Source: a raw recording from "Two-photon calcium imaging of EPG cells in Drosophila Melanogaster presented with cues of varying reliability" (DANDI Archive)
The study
The authors image EPG neurons, the head-direction (compass) cells of the Drosophila central complex, in head-fixed flies walking on an air-supported ball, with a visual stripe and/or wind as direction cues. They ask how cue reliability shapes the head-direction signal and how cues are combined and learned.

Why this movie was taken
It is one of many recordings in the collection, not chosen for what it shows. Fly 30, an adult female (60D05/GCaMP7f), sees a bright stripe rotating in open loop, independent of her turns; its speed, direction and position are not in the file. Two-photon imaging covers the protocerebral bridge, which runs across the frame; each half maps the full circle of directions. GCaMP7f brightens with calcium. Top: fluorescence, mean of 12 planes. Bottom: rise above each pixel's 20th percentile, more smoothed; leftover brain movement also shows there. Two volumes are averaged per frame: 138 frames, 0 to 29.88 s, about 0.22 s apart. Motion was corrected in-plane only; the view may be rotated or mirrored. Scale not recorded. Ball heading, logged every 1 s to 27 s, swings back and forth while drifting from 0 to about -244 degrees.

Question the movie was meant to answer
How does EPG activity across the bridge behave over time while the stripe rotates independently of the fly's turning?

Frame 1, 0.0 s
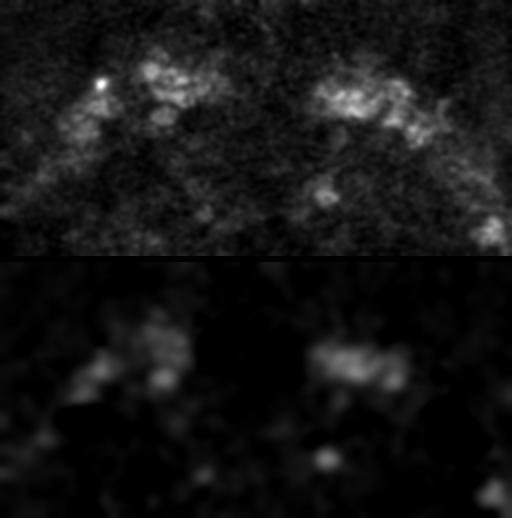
The EPG neurons are the fly's compass cells. From other work, their dendrites tile the ring-shaped ellipsoid body and their axons end in the glomeruli of the protocerebral bridge, so a single bump of activity on the ring appears as one bump in each half of the bridge [PMC5440168]. Local excitation and broad inhibition, partly through Delta7 neurons in the bridge, keep the bump compact. PEN neurons push it around when the fly turns, while visual ring neurons tie it to landmarks. Here the stripe moves independently of the fly's turning, so vision and self-motion can disagree, and the test is whether the bump follows the stripe, the turns or neither.

At the start, EPG calcium is raised in part of each half while the outermost glomeruli stay near baseline, as expected of a paired heading signal. In one half, the active terminals form a continuous patch from near the midline to mid-arm. In the other, signal appears both in an inner group and more laterally, and round spots, probably EPG cell bodies or neurites, stand out below the bridge. The lateral group and the spots should not be read as heading activity yet: imaging has only just begun, and the focus is probably still settling. One frame cannot show which cue is setting this heading.

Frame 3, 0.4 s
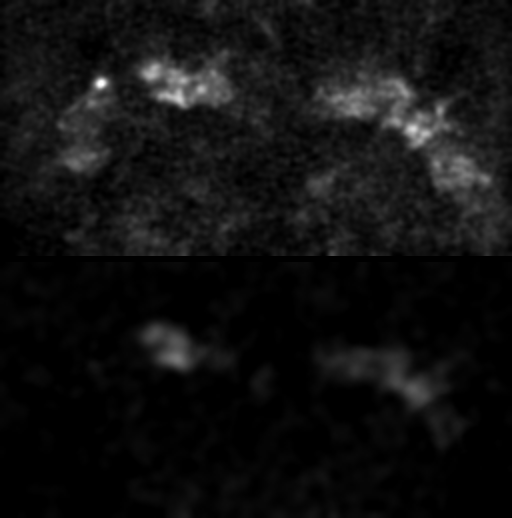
The paired EPG bump has started to shift along the bridge. In the half that began with a continuous patch, terminals near the midline dim while the next glomeruli outward become the strongest, with a faint rise one step farther out. In the other half, the inner group remains active and gains a weak extension toward the midline. Both bumps therefore lean the same way around the ring, outward in one half and inward in the other, as expected if one ring bump is rotating. The old positions fade gradually, probably because of slow GCaMP7f decay.

The lateral group and round spots disappear almost at once, as expected if the focus was settling, so the first step of the shift is uncertain; the same lean continues once the glomerular outlines are steady. The ball's heading changes by only about 1 degree over the first second, so a net turn is not an obvious cause. A moving stripe, a brief turn and its return, or free drift of the bump remain possible, and 0.4 s is too short to tell.

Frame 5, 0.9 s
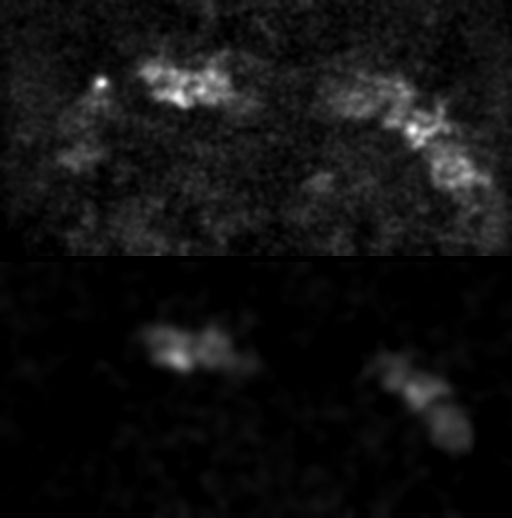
The paired EPG bump moves on in the direction it began to lean, and the case for real heading movement is now stronger. In the half where activity began near the midline, those inner terminals fall almost to baseline, mid-arm terminals stay strongest, and the next glomerulus outward switches on. In the other half, the established group stays active while its neighbour toward the midline rises, with a faint extension beyond it. The glomeruli hold their outlines while calcium shifts between them, which argues against brain movement as the cause.

Both leading glomeruli are clearly up by 0.7 s, but the old inner terminals take until 0.9 s to fade. Probably PEN input excites the leading side, while inhibition silences the trailing side and GCaMP7f decay stretches its tail. The bump's centre has moved roughly one glomerulus or less since 0.4 s, nearly all of it by 0.7 s, after which it holds still. The ball shows almost no net turn in this first second, so this excursion is more likely visual or spontaneous than a response to a completed turn.

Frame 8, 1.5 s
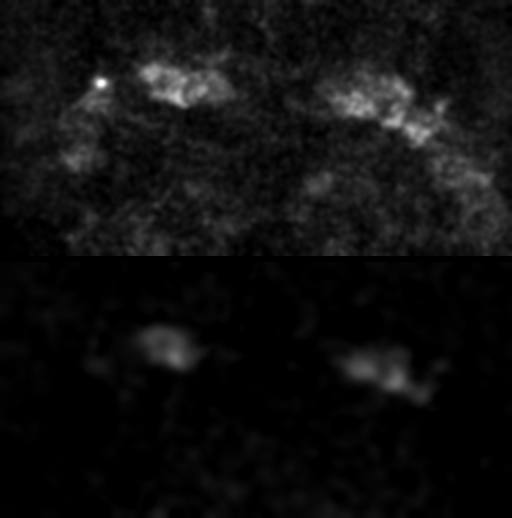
The EPG bump reverses: after holding near 0.9 s it travels back around the ring, by roughly 45 degrees at 1.5 s, or about one glomerulus. In the half where activity had spread outward, the outermost active glomerulus loses nearly all its raised calcium by 1.1 s while the next ones inward switch on, and by 1.5 s the inner terminals dominate with the older one fading behind them. In the other half, the extension toward the midline dies away and leaves a compact patch farther out. The two halves turn back together, so this is one ring bump changing direction, not separate fading on each side.

Here loss and gain overlap, so the lag at the trailing edge noted earlier is not a fixed feature. Inhibition, probably partly from Delta7 neurons, may silence the old position as the new one is recruited. If each glomerulus covers about 45 degrees, as known from other work [PMC9477501], the bump returns at about 70 degrees per second. The ball turns only some 20 degrees in all by 2 s, so turning alone is a poor match; the stripe or drift of an unanchored bump could be responsible.

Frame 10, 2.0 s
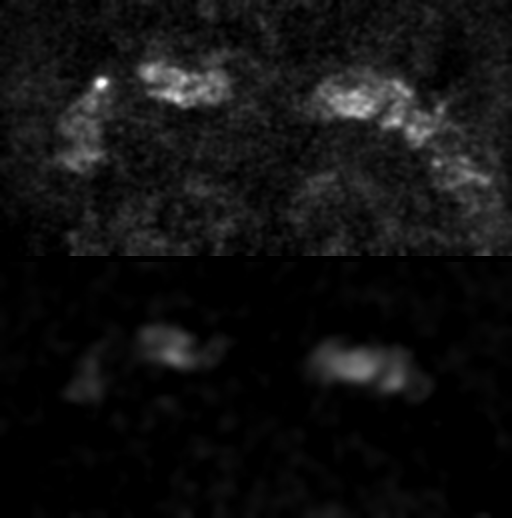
The EPG bump continues its return and by 1.7 s is back near the heading it held at the start, where it stops and slips slightly the other way by 2.0 s. In the half where activity now travels toward the midline, GCaMP7f signal spreads into the next inward terminals by 1.7 s and persists at 2.0 s. The strongest signal settles in the glomerulus just behind, and the outermost trailing one loses most of its activity. In the other half, terminals along the outer arm rise weakly, the expected partner of that advance; the mid-arm patch dips at 1.7 s and recovers by 2.0 s.

The bump has so far swung one way and back without going around, which looks more like a signal not yet held by a steadily moving landmark than like tracking of one. The ball turned about 19 degrees between 1 and 2 s, much less than the bump's swing, so the fly's turning does not simply account for it. The stripe's position is not recorded, so a stripe that had not yet started cannot be told from a bump that had not yet locked to it.

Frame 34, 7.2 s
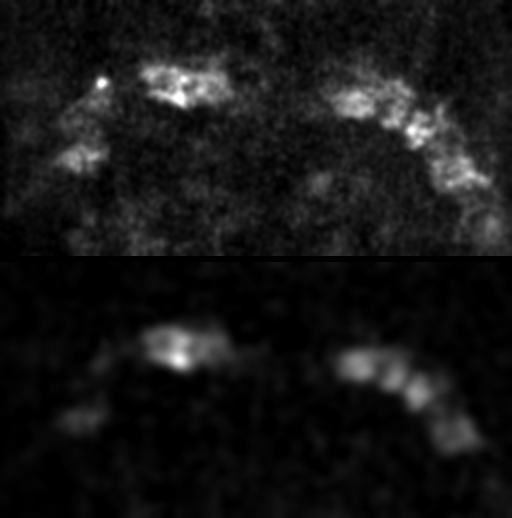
The EPG bump turns back once more and then begins to circle the compass map. From 2.0 to 2.6 s it retreats by about 100 degrees: one half's activity runs outward to the outermost glomerulus, the other's spreads toward the midline. From 2.6 s both halves run the opposite way and keep going; the turn from 5.2 to 7.2 s averages about 190 degrees per second. In one half, active terminals shift from mid-arm to the outermost glomerulus, then reappear beside the midline and move outward again. In the other, activity runs inward to the midline and restarts at the outer tip, which switches on by 6.1 s while inner terminals are still fading. Opposite ends of each half therefore carry neighbouring headings, as expected of a ring.

The fly begins to turn as circling starts, by 53 degrees between 2 and 3 s, and then swings back and forth at every logged second, about once per bump turn. Swings of 31 to 50 degrees that cancel cannot carry the bump through full circles. The stripe is the likelier driver, probably through visual ring neurons, while the fly probably turns toward it on each pass. Stripe position is unrecorded, and a one-second log barely resolves a 2 s rhythm.

The 5.2 and 7.2 s patterns nearly match, including a broad, weaker chain of glomeruli in one half; fast movement plus GCaMP7f decay may blur it.

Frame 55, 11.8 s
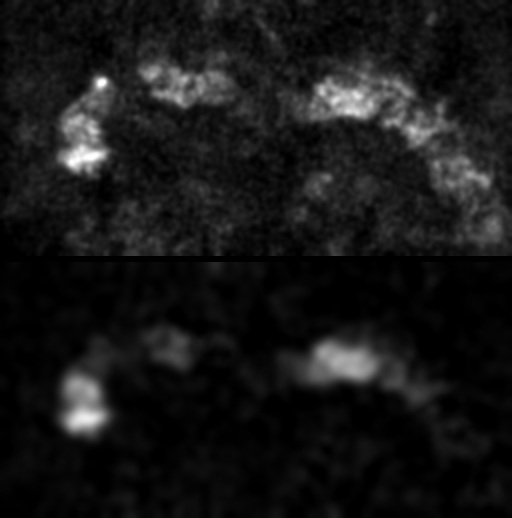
The EPG bump is still circling the compass map in the same direction, completing almost another turn from 9.8 to 11.6 s, at nearly 200 degrees per second. In one half of the bridge, active terminals reach the outer tip, then activity restarts near the midline and spreads outward again. In the other, it fades toward the midline while the outer tip ignites, then runs inward. The 11.1 s pattern closely resembles 7.2 s, two turns later. The ball keeps swinging in step, about once per turn, with swings of 27 to 73 degrees that largely cancel. A bump that always goes forward while the turning alternates strengthens the case for the open-loop stripe acting through visual ring neurons, with the swings as the fly's own response to it, though the stripe's position is unrecorded.

The broad chain of glomeruli recurs at the same heading, while the bump is compact at other headings, so blur from movement and decay is probably an incomplete explanation; uneven labelling or sampling along the bridge may contribute.

At 11.8 s, the outer tip has not reignited as it had at 10.0 s. Only about 1.8 s separate the two, slightly less than one turn at the average pace, so the bump is simply a little earlier in its cycle.

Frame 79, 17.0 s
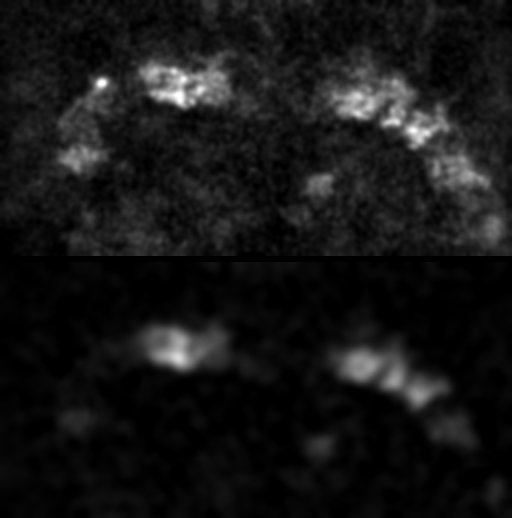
The EPG bump is still circling the compass map in the same direction, but not perfectly smoothly. Around 14.0 s activity briefly spreads weakly over much of the bridge, with both outer tips and the midline partly active, and the bump skips about 100 degrees in one frame. The pulse in one outer glomerulus that follows is shorter and weaker than its neighbours. By 15.0 s the bump is compact and back on its usual timing. The ball makes its largest swings of the recording just then, 63 to 85 degrees each second from 13 to 16 s, so strong self-motion input may have briefly competed with the visual signal, although the cause is not tested here.

From 15.0 to 17.0 s the bump completes another full turn and returns to a nearly identical pattern, including the broad chain of glomeruli in one half. The 15.7 s pattern likewise repeats 11.8 s two turns later, roughly 185 degrees per second. A rhythm that recovers its phase after a skip fits an external, steadily turning stripe, acting through visual ring neurons, better than free drift.

Within the turn, activity restarts at one half's outer tip by 16.1 s and dwells there until 16.6 s, then spreads inward by 17.0 s. The other half's outer tip fades slowly while terminals near the midline take over, probably from slow inhibition, GCaMP7f decay or uneven sampling.

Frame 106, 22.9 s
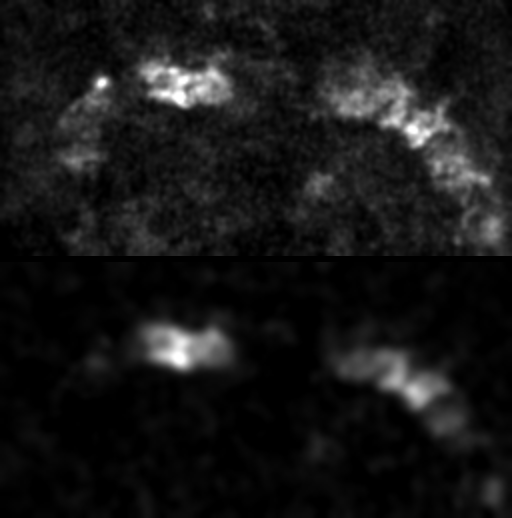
The EPG bump keeps circling the compass map in the same direction, and nothing suggests that it is weakening or breaking loose. Just under three more turns fit between 17.0 and 22.9 s, at about 2 s each. The bump returns slightly earlier in its cycle than at 17.0 s, with both halves of the bridge lagging the same way, so their activity remains coupled. Meanwhile the ball swings 32 to 70 degrees and back about once per turn. Because those swings cancel while the bump only goes forward, they cannot be what winds it around; the open-loop stripe, probably acting through visual ring neurons, remains the better candidate, and the swings are probably the fly's attempts to follow it.

In the latest turn, one half's outer tip switches on by 21.6 s while its inner terminals fade, then dominates from 21.8 to 22.5 s. Meanwhile the other half's activity restarts near the midline and shifts outward. The dwell seen at this heading at 16.1 to 16.6 s is therefore probably not a full pause of the bump; slow calcium decay or merged or unevenly sampled glomeruli could prolong the signal locally.

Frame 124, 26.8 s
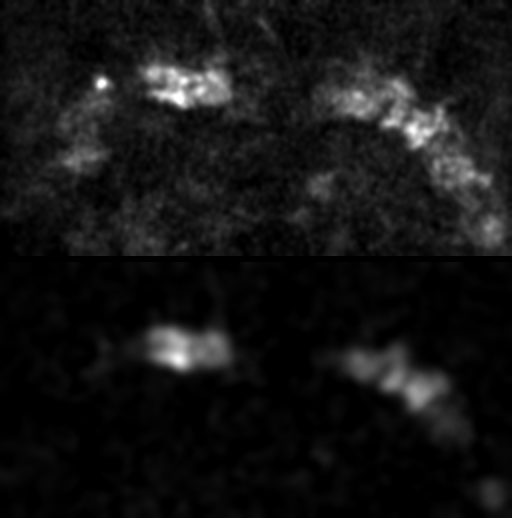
The EPG ring still carries the bump around at the same average pace: patterns at 22.9, 24.9 and 26.8 s nearly match in both halves of the bridge, two turns of about 1.95 s each. The pace within them is less even. The bump stalls from 26.2 to 26.4 s with one half's outer tip bright, then skips forward about 100 degrees by 26.6 s and regains its timing. Such catching up again fits an external stripe, probably acting through visual ring neurons, better than the ball's swings. Those look smaller from 24 s, partly because the one-second log no longer falls on their extremes.

The brightest terminals stay bright, but calcium summed along the bridge is roughly 15% below its mid-recording level, so mild adaptation, a narrower bump or small focus drift is possible.

In the turn before the stall, one half's activity reaches its outer arm at 25.1 s and restarts near the midline by 25.7 s. The other half's runs inward, then reignites laterally between 25.5 and 25.7 s. Near-midline terminals stay weak while their lateral partners are bright, which favours uneven labelling or sampling over a weakened bump.

A fainter spot lies beyond one half's bright outer terminal and brightens about a quarter of a second after it. EPGt neurons of the last glomerulus would be expected to bridge the ring's ends, ahead of that terminal in this direction [PMC9477501], so a cell body or neurite fits better.

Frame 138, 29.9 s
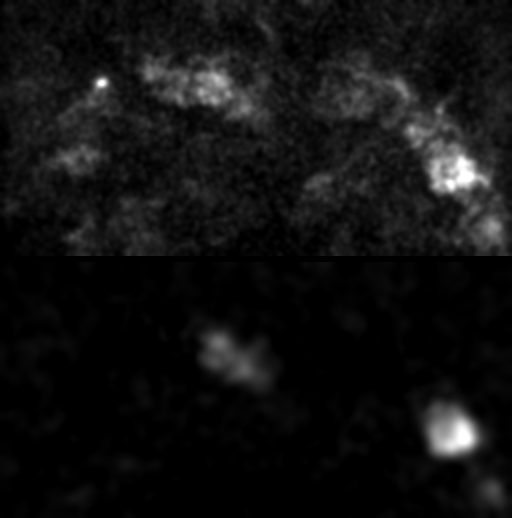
The EPG bump reverses at about 29.1 s, ending more than 26 s of forward circling. Its pace had already become uneven: between 27.3 and 27.5 s it skips forward by about 140 degrees, with weak activity spread over much of the bridge. From 28.1 to 29.0 s it moves the usual way, with one half's outer terminals passing activity inward and the other half's activity moving from near the midline to mid-arm. Then it retraces that path by roughly 115 degrees. By 29.4 s the outer terminals rise again as inner ones fade, and by 29.9 s they dominate, while the other half slides back toward the midline. The halves retreat together, at least as fast as they had advanced.

The alternative, a stall followed by a fast forward catch-up, is unlikely. It would have to cross the rest of the ring in under half a second, and the terminals recruited on a normal forward pass, near the midline in one half and along the outer arm in the other, show no such rise, although GCaMP7f decay should have left a trace. The 29.9 s pattern resembles 28.1 s because the bump has come back, not because it has gone around.

A stripe reversal, a fly turn or loss of the bump's hold on the stripe could cause this. None can be checked, because stripe position is unrecorded and ball heading ends at 27 s.

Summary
EPG neurons hold the fly's heading as one activity bump on the ellipsoid-body ring, which their axons repeat in each half of the protocerebral bridge. From other work, local excitation and broad inhibition keep the bump compact, while PEN neurons (turning) and visual ring neurons (landmarks) move it.

Here the bump first swings without going around: one way until about 0.7 s, back until 1.7 s, and back again by about 100 degrees until 2.6 s. (The first frame is unreliable because focus is settling.) From 2.6 to 29.0 s it circles in one direction, about 13 turns at roughly 185 degrees per second. Activity moves outward in one half and inward in the other, and the two halves stay coupled throughout. Brief stalls and skips of about 100 degrees or more, near 14.0, 26.5 and 27.4 s, are followed by a return to the rhythm.

Near 29.1 s the bump reverses and retraces roughly 115 degrees by the end. Both halves show it, and the terminals a forward pass would light stay dark.

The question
The movie answers this partly. The paired EPG bump persists and circles the compass map, and direction can be followed through every frame from 2.6 to 29.0 s.

Some 4,700 degrees of travel far exceed the ball's 244-degree drift. The ball is not unrelated, however: from 3 s it alternates direction at every logged second, swinging about once per bump turn and in step with it. Swings that cancel cannot wind the bump in one direction, so the likeliest reading is that the open-loop stripe drives the bump, probably through visual ring neurons, and also provokes the fly's turning. A rhythm of nearly the same period appears in open-loop recordings of two other flies but not in two further ones, including another recording of one of the same flies, as expected if the stripe's movement sets it. It remains an inference: stripe speed, direction and position are missing, so tracking accuracy, lag and the cause of the reversal cannot be tested.

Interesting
1. Circling takes about 2.6 s to engage, and the bump wanders back and forth first. The fly, almost still at first, begins turning at 2 to 3 s too. The stripe may have just started, or vision may at first have failed to capture the bump. The reversals are clear, their cause is not; align stripe onset with bump and turning across trials.

2. The bump's skips may mark moments when cues compete. Near 14.0 s activity spreads weakly over the bridge and one outer glomerulus gives its weakest, shortest pulse, during the ball's largest swings. The timing then recovers. Self-motion input might briefly pull against the visual signal; regress skips, amplitude and width on finely sampled turning and residual brain motion.

3. A faint spot beyond one bright outer glomerulus brightens about a quarter of a second after it and only weakly. EPGt neurons would be expected to bridge the ring's ends and so lead it in this direction, which favours a cell body or neurite. Low confidence; use anatomical registration, single-cell labelling and per-plane imaging.

